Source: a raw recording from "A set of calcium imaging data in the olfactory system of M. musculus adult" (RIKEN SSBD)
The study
The authors use two-photon GCaMP imaging in living adult mice to record sensory neuron cell bodies in the nose, their axon terminals in olfactory bulb glomeruli, and mitral/tufted cells. They compare activity during nasal airflow (natural breathing, artificial sniffing or continuous flow) and during odors at several dilutions.

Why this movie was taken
It is one of repeated trials at airflow rates 100, 200 and 300 (probably mL/min) in one field, posterior1; this is rate 300, trial 1. GCaMP (variant not recorded) reports calcium in olfactory sensory neuron axon terminals in glomeruli. Both panels show the same 509 x 509 µm field. Left: fluorescence, lightly smoothed. Right: change from the 0-9 s mean (black none, red +12%, yellow +32%, white +60% or more, blue -10%, cyan -20%), blurred by 4 µm. There are 104 frames, 0.429 s apart, as a 3-frame running mean, over 0-44.2 s. Stimulus times are not recorded; onset near 13 s is inferred from sampled trials of this series, and the end is not given. Single sniffs cannot be resolved, fast flicker may be aliasing, and motion and bleaching are uncorrected.

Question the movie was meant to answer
Does calcium in these axon terminals change with nasal airflow, and if so where, when and in which direction?

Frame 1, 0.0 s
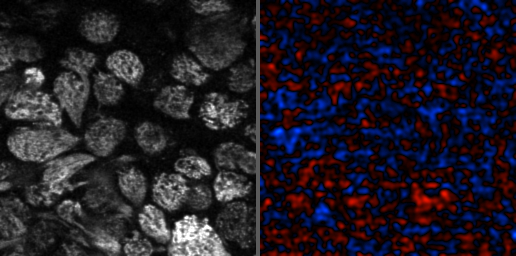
Each rounded island here is a glomerulus, where axons of olfactory sensory neurons converge. In mouse olfactory bulb generally, nearly all axons entering one glomerulus come from neurons expressing the same odorant receptor. Spikes arriving from the nose open calcium channels in the terminals, and calcium triggers glutamate release onto mitral/tufted and local juxtaglomerular cells. GCaMP reports that presynaptic calcium. The speckled interiors fit labelled terminals interwoven with unlabelled dendrites; the dark surrounds probably hold juxtaglomerular cells, and the streaks between tapered glomeruli look like incoming axon bundles. Unequal resting brightness may reflect axon density, expression or depth as much as calcium.

The experiment asks whether airflow alone drives these terminals. Other work shows that many sensory neurons respond to pressure through the same cAMP pathway used for odors, while GABA and dopamine can suppress release presynaptically, so either direction is possible.

At present the terminals are near baseline, well before the inferred onset. Changes are weak and mixed: a teardrop glomerulus and a small one near the axon bundles sit slightly low, and a few others slightly high. These may be spontaneous or breathing-related fluctuations, but bands running across glomerular borders suggest noise or scan-time motion, so no glomerulus can yet be called active.

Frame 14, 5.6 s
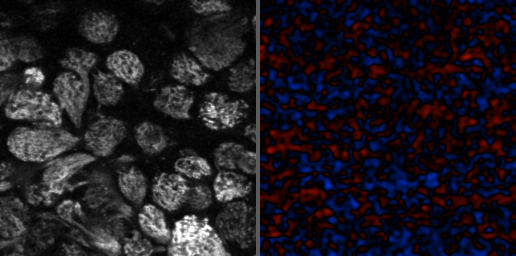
The sensory terminals stay near resting calcium, with no sustained response in any glomerulus, as expected before the inferred airflow onset. The teardrop glomerulus that began slightly low does not stay low, and the tapered, fibrous glomerulus below it dips briefly near 4.7 s but is back near its mean by 5.6 s. Such short, reversible shifts, in bands that cross glomerular borders, argue against a receptor-specific input.

The most repeatable hint is the coarse, net-like glomerulus beside a small dim one: its terminals look patchily high at several moments up to 4.7 s, then lose that excess by 5.6 s. This could be weak spontaneous or breathing-driven firing of its sensory neurons, but it barely exceeds the noise. Each glomerulus keeps its resting brightness and internal texture, so this interval mainly sets the fluctuation that an airflow response, up or down, must exceed.

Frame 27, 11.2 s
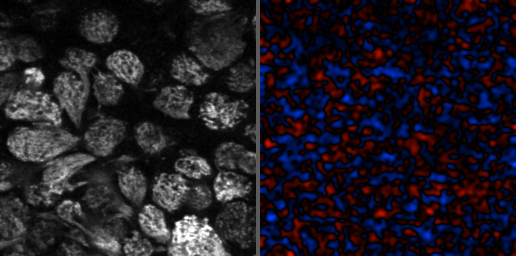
The sensory terminals remain at rest through 11.2 s, still ahead of the inferred airflow onset, and no glomerulus shows a sustained rise.

The one reasonably local change is in the coarse, net-like glomerulus: its terminals sit patchily low from about 7.3 s, lowest near 8.6-9.4 s (about -3% on average, -8% in patches), and are back to mixed flicker by 11.2 s. Since it was high earlier, its axons may be undergoing a slow fluctuation in spontaneous or breathing-driven firing, or in presynaptic inhibition. The early excess also raises the 0-9 s mean and so exaggerates the dip. Recovery argues against simple bleaching, but a small focus shift could mimic it, and at 9.4 s the low patch spills slightly into neighbours.

The round, bright glomerulus beside the upright, downward-tapering one shows patches of about 2-3%, and at 11.2 s it is high above and low below, which fits noise or slight tissue movement better than uniform drive to its axons.

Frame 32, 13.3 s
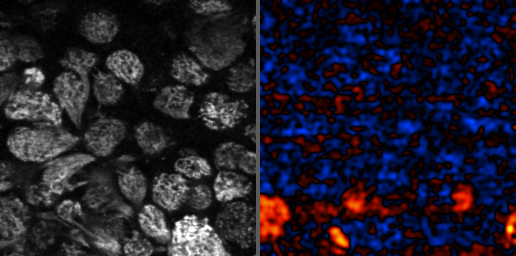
Calcium has begun to rise in the sensory terminals of a few glomeruli. They are still at baseline at 12.9 s, then reach about 8-16% at 13.3 s, matching the inferred airflow onset; repeats at this flow rate start in the same frame. The clearest responders are the dim glomerulus at the lower left edge, a dim one among the axon bundles, a small spot farther along those bundles, the small dim neighbour of the coarse, net-like glomerulus, and one at the lower right edge. The large, brightest glomerulus in the same rows hardly changes, so the rise is glomerulus-specific, unlike the earlier bands.

This selectivity fits airflow-driven spikes in neurons expressing particular receptors, probably by mechanical activation of the cAMP pathway, though trace odor in the air could do the same. Dimness also exaggerates percentage change.

All responders lie low in the field, and the dim one among the bundles is up about 13% in its lowest part but hardly at all in its upper part. Such a step within one glomerulus suggests that the onset fell mid-scan, so silence higher up, including most of the net-like glomerulus, is not yet informative. The slight dip elsewhere crosses glomerular borders and is not clear suppression.

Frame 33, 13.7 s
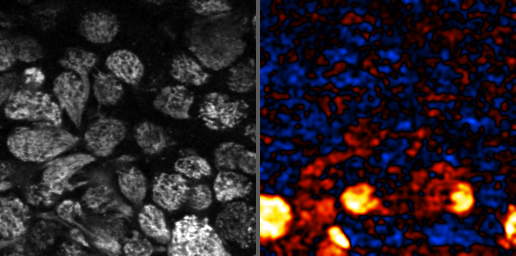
The airflow-responsive sensory terminals are loading calcium fast: the five early responders go from about 8-16% to 30-47% within one frame. The running mean stretches a sharp onset over several frames, so the true rise is probably steeper. Even so, such a climb fits a sustained burst of axonal spikes, with calcium entering faster than the terminals clear it.

A second, weaker group is just emerging at about 3-5%: the fibrous, tapered glomerulus, mainly along its upper side, the round one above it, the small terminals near the lower-left responder, the net-like glomerulus and the oval one above it. Most of these lie in rows scanned before the onset, so much of their one-frame lag is probably scan timing rather than slower recruitment. The small terminals near the lower-left responder lie below that line, so their neurons may truly start later or more weakly.

The upper glomeruli still only flicker. The first full scan after onset carries only part of the running mean here, so their silence argues only weakly for selectivity. The brightest glomerulus is no lower than just before onset, so it shows no suppression yet.

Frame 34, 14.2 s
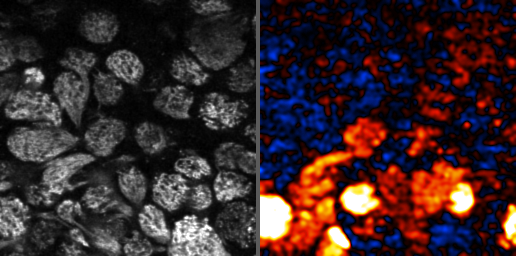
Airflow-driven calcium is still building, and the recruited set of sensory terminals is now clearer. The strongest responders approach or pass the +60% limit, so their peak can no longer be read on this scale. Entry is evidently still outpacing clearance, as expected if their axons keep firing.

The weaker group has grown about three- to four-fold, to about 11% in the round glomerulus and the oval one above the net-like glomerulus, and about 13-18% in the net-like and fibrous ones and the small terminals near the lower-left responder. The rise now fills the round glomerulus and spreads inside the fibrous one, making sideways movement a poor explanation. Because both groups climb together once scan timing is allowed for, the second may simply have a smaller response, perhaps from fewer or less sensitive neurons, rather than a later start.

The spindle-shaped glomerulus beside the axon bundles is up about 7%, as is the one beside the brightest; the large dim one at upper right is still near noise. The teardrop and upper-left glomeruli stay flat or slightly low, so recruitment remains selective, without clear suppression.

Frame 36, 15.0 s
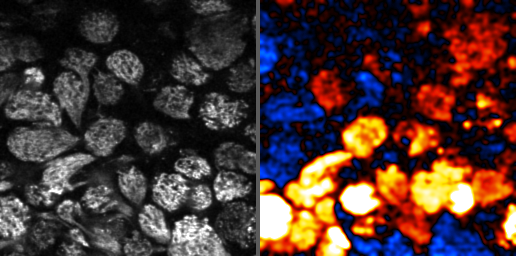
Airflow-driven recruitment is widening up the field, so the early silence there partly reflected scan timing and small responses. The upright, downward-tapering glomerulus, the large dim one at upper right, another midway between them and one at the right edge now show rises of about 8-14%. Terminals already responding keep loading calcium: the round glomerulus and the oval one above the net-like glomerulus reach 26-28%, the fibrous and net-like ones about 35-45%, and the spindle-shaped one near 20%. The strongest responders gain little more, so entry and clearance are nearly balanced in them. This graded spread fits several receptor populations with different sensitivities, though weaker rises also emerge from noise later.

Activation is uneven inside some glomeruli. A small dim one responds mainly along one side, and small foci strengthen around a bright, coarse neighbour; these may be a few active axons or overlapping inputs.

Other terminals are starting to lose calcium: the upper-left edge glomerulus and terminals among the lower axon bundles are about 7-10% low, and the broad horizontal, brightest and small dim one beside the upright responder about 4-5%. This change since 14.2 s makes reduced firing or presynaptic inhibition plausible, but movement could also contribute.

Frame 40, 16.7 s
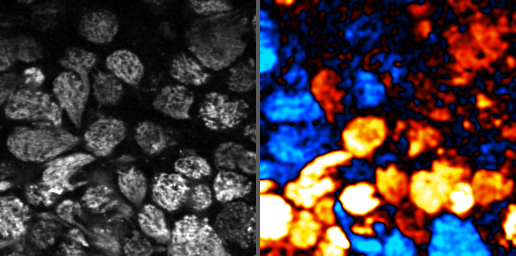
Airflow now appears to push sensory terminals in opposite directions. The low glomeruli keep losing calcium: the broad horizontal and teardrop ones, the small dim one beside the upright responder, and the brightest are down by about 11-16%, and the upper-left edge one and terminals among the lower axon bundles by nearly 20%. These falls deepen steadily, respect glomerular borders, flank the still-raised upright responder and recur in the same glomeruli in repeats at this flow, so suppression is now more convincing than bleaching, although a focus shift that recurs with each flow remains possible.

A fall requires some resting calcium to lose. Mouse olfactory neurons fire spontaneously at receptor-specific rates [PMC13116878], so flow may reduce that firing, or active glomeruli may recruit interneurons whose GABA or dopamine restrains calcium entry [PMC7304284]; the later build-up fits either, since calcium clears slowly.

The strongest responders look flat only because they exceed the display limit: their fluorescence peaked near 15 s and has already lost about 5-25% of its rise, fitting early adaptation. The upper arm of the fibrous glomerulus still gains, implying continued firing. The glomerulus midway to the upper-right one fades almost to baseline, perhaps through adaptation or delayed inhibition.

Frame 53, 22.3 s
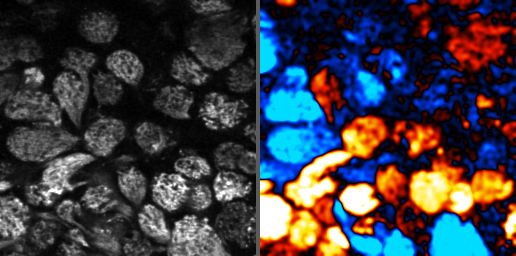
Two lasting, opposite states have now settled into the sensory terminals. The low group has reached the -20% floor of the display: the upper-left edge glomerulus, terminals among the lower axon bundles and the brightest by about 18 s, then the broad horizontal and teardrop ones by 22.3 s. Their fluorescence slips only slightly further, so the true loss may be somewhat larger. Having barely drifted before onset, they are unlikely to be simply bleaching, and raised neighbours argue against a whole-field focus change. The tissue has slid sideways by about 0.5 µm, too little to cause such losses, but depth is not measured. A decline over several seconds is slower than calcium clearance usually is, so ongoing input is probably waning progressively, or slow GABA-B or dopamine-D2 inhibition is building; release itself is not measured.

The strongest responders still sit near the display limit, but their fluorescence has lost about a fifth to two-fifths of its peak rise. The round and spindle-shaped glomeruli lose about a third and the oval one more than half, consistent with adaptation or partial inhibition. The net-like glomerulus and the fibrous one's upper arm hold theirs, suggesting persistent drive. The glomerulus midway to the upper-right one has crossed to about -6%, so its response appears biphasic.

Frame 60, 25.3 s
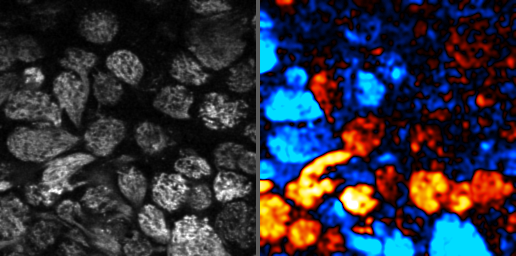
The excitatory drive to the sensory terminals now appears to be ending. Calcium starts to fall by about 24.0 s and drops quickly in nearly all raised glomeruli. The lower-left responder and the small neighbour of the net-like glomerulus come down from near the display limit to about 25%, the round one falls from about 18% to 8%, and the large upper-right one is almost at baseline. Adaptation would probably stagger these declines, so their synchrony, at the same time in repeats at this flow, suggests the flow stopped near 23.5-24 s. With calcium entry reduced, most terminals clear their load over 1-2 s, probably stretched by GCaMP unbinding. The dim responder among the axon bundles remains highest, near 50%. The lower-right edge responder had at least as large a rise and is already below 10%, so the bundle terminals probably clear more slowly or keep some drive, rather than merely falling from a higher peak.

The low glomeruli do not rebound together with this: the brightest stays at the display floor with little change in its fluorescence, while the teardrop, upper-left and broad horizontal ones ease only slightly. Such asymmetry fits slow presynaptic inhibition or delayed return of ongoing firing.

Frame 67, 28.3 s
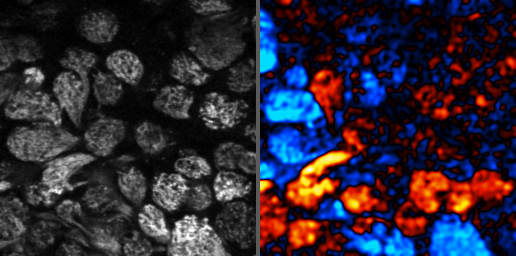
The sensory terminals are moving back toward rest from both directions, at different rates. The dim responder among the axon bundles falls to about 20%, the lower-left one to about 10%, and the round and spindle-shaped glomeruli are at baseline. The fibrous glomerulus clears slowly and, still near 30% along its upper arm, is now the highest; its axons probably keep firing longer. The sideways drift of about half a micrometre would add only a few percent there, though a change in depth could add more.

The low group has begun to recover, seconds after the excited terminals started falling. The small dim glomerulus beside the upright one eases first, to about -9%, then the brightest rises from about -20% to -16% after 26.6 s, with the broad horizontal and upper-left ones close behind. This reversal weakens bleaching further and fits fading presynaptic inhibition or returning spontaneous firing.

The upright glomerulus gains from about 6% to 11%, the one beside the brightest rises by about 10%, and the one midway to the upper-right glomerulus moves from slightly low to slightly high, a recovery also seen in repeats. Release from inhibition could explain these late rises, but they are close to noise.

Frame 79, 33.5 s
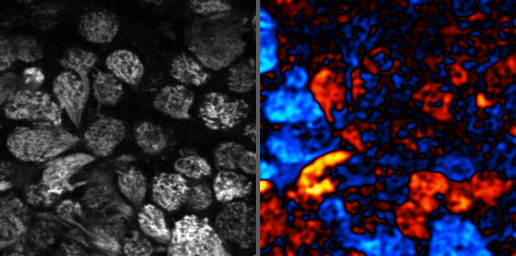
Most airflow-loaded sensory terminals have finished clearing calcium, leaving a smaller, slower residue. The dim responder among the axon bundles falls steadily from about 20% to baseline by 33.5 s, a long tail that fits slow clearance or waning drive in these terminals. The small terminals near the lower-left responder also fade.

The fibrous glomerulus, by contrast, stays at about 20-25% on average, and the upright and net-like ones and the one beside the brightest hold about 10%. Plateaus this long after the presumed flow stop are hard to explain by slow clearance alone. Persistent firing or post-inhibitory release is possible. The remaining sideways drift is too small to produce the fibrous plateau, but a small lasting change in depth could leave such offsets.

Recovery from suppression is uneven. The small dim glomerulus beside the upright one returns to baseline and the broad horizontal one eases a little, while the brightest stays near -12%. The oval glomerulus above the net-like one sits near -5%, too little to separate late inhibition from drift.

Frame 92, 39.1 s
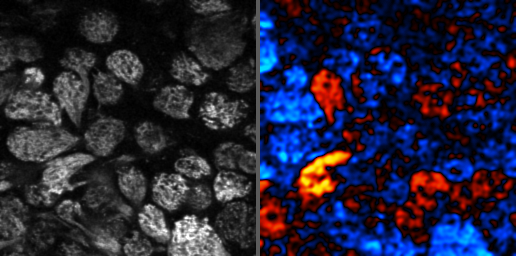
Few terminals are still shedding calcium; most now hold small offsets rather than relaxing together. The small neighbour of the net-like glomerulus is the clearest exception, fading from about 14% to 6-7% by 35-37 s, as expected when clearance outlasts drive in a strong responder. The fibrous glomerulus stays at about 20-25% and the upright one near 10%, with no visible decay. That flatness makes slow calcium or GCaMP kinetics an unlikely cause and leaves persistent firing or a lasting depth offset.

Around 35-36 s several raised glomeruli weaken while many others dip by about 2%, then partly recover by 37-38 s. Such a shared shift better fits breathing, movement or a global state change than receptor-specific input.

Suppression eases only slowly. The broad horizontal glomerulus and terminals among the lower axon bundles move closer to baseline, but the brightest remains about 13% low. Glomeruli that never clearly responded are now about 3-4% low, as is much of the oval one's -5%, so slight bleaching or drift may contribute to these remnants, though not to most of the brightest one's deficit.

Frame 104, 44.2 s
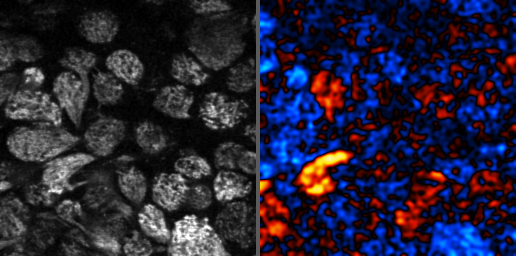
The sensory terminals end near rest but not exactly at their starting state. The broad horizontal glomerulus and the upper-left edge one lose part of their remaining deficit by 44.2 s, to about -7% and -4%. Bleaching cannot reverse, so these gains fit fading inhibition or returning spontaneous firing. The oval one stays near -5%, close to the drift of quiet glomeruli, and the brightest about 11% low.

The fibrous glomerulus still holds about 20-25%, and the upright one about 9%, without decay some 20 s after the presumed flow stop. Lasting firing or a depth offset remain the candidates. In the net-like glomerulus the small remaining rise fades to about 4% and breaks into patches, mostly near noise.

Across the trial, airflow probably drove rapid calcium entry in selected glomeruli and slower loss in others, with most excited terminals clearing within seconds. Repeats at this flow show the same signs, timing and late fibrous excess, so these changes are reproducible, but they do not show whether receptor mechanosensitivity, trace odor or presynaptic inhibition caused each one.

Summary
Olfactory sensory neurons send axons from the nose into glomeruli, where spikes open calcium channels in the terminals and calcium triggers glutamate release. GCaMP reports that calcium, not release itself. Until 12.9 s the terminals stayed near rest, with only weak fluctuations. At 13.3 s, near the inferred airflow onset, calcium rose in about five glomeruli near the lower axon bundles; those higher up appeared a frame later at least partly because they are scanned earlier in each frame. By 14.2 s the strongest neared the +60% display limit, and weaker responders joined through 15.0 s. The strongest peaked near 15 s and then lost about a fifth to two-fifths of their rise by 22 s, which the display limit hides. From about 14.6 s other glomeruli, including the brightest and the broad horizontal one, lost calcium gradually, reaching -20% or lower. This probably reflects less ongoing firing or presynaptic inhibition. Raised terminals fell together from about 24.0 s, suggesting that flow stopped, and most neared baseline by 28-34 s. Low glomeruli recovered later and incompletely. At 44.2 s the fibrous glomerulus remained about 20-25% high, the upright one about 9% high and the brightest about 11% low.

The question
Yes, with airflow inferred as the cause. Terminal calcium changes in both directions, glomerulus by glomerulus. Rises start at 13.3 s, are strong by 15 s, and mostly subside between 24.0 and 28.3 s. Decreases emerge at 14.6-15.0 s, are deepest around 20-25 s and partly reverse by 44.2 s. Three repeats at this flow show the same glomeruli, signs and timing, which rules out chance fluctuation. Stimulus times are unrecorded. The tissue also slides sideways by about 0.5 µm with each flow, too little to cause these changes, but a depth shift that recurs with flow is not excluded. The movie cannot separate mechanical activation from trace odor or resolve single sniffs. In single trials at rates 200 and 100 most rises are smaller, so response strength probably grows with flow.

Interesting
1. The fibrous glomerulus stays about 20-25% high some 20 s after most terminals began clearing, and a similar excess recurs in every repeat at this flow. Its axons may keep firing, but a depth offset that returns with each flow is possible. Sideways drift is too small to explain it. Low to moderate confidence; motion-corrected volumes or a calcium-insensitive red marker would test it.

2. Calcium losses develop and recover more slowly than the rises. Slow GABA-B or dopamine-D2 inhibition could do this, as could reduced spontaneous firing. In one trial at rate 100, the broad horizontal glomerulus and the small dim one beside the upright one fall almost as far, or farther, although the strongest rises shrink several-fold and the tissue moves less. That weakens movement and inhibition proportional to neighbours' activity, though inhibition could already be saturated. I am confident of the timing, less of the cause. Local receptor blockers, plus imaging of the same neurons' cell bodies in the nose, would separate bulb from nose.

3. The sign of a response can depend on flow. The upright glomerulus rises in all four trials at rate 300 but ends slightly low during flow in the single trials at 200 and 100. The one midway to the upper-right glomerulus goes from a rise to below baseline at 300 and 200 but stays raised at 100. Excitation and suppression may therefore compete within one glomerulus. Low to moderate confidence; more trials at each rate with receptor-tagged glomeruli would test it.

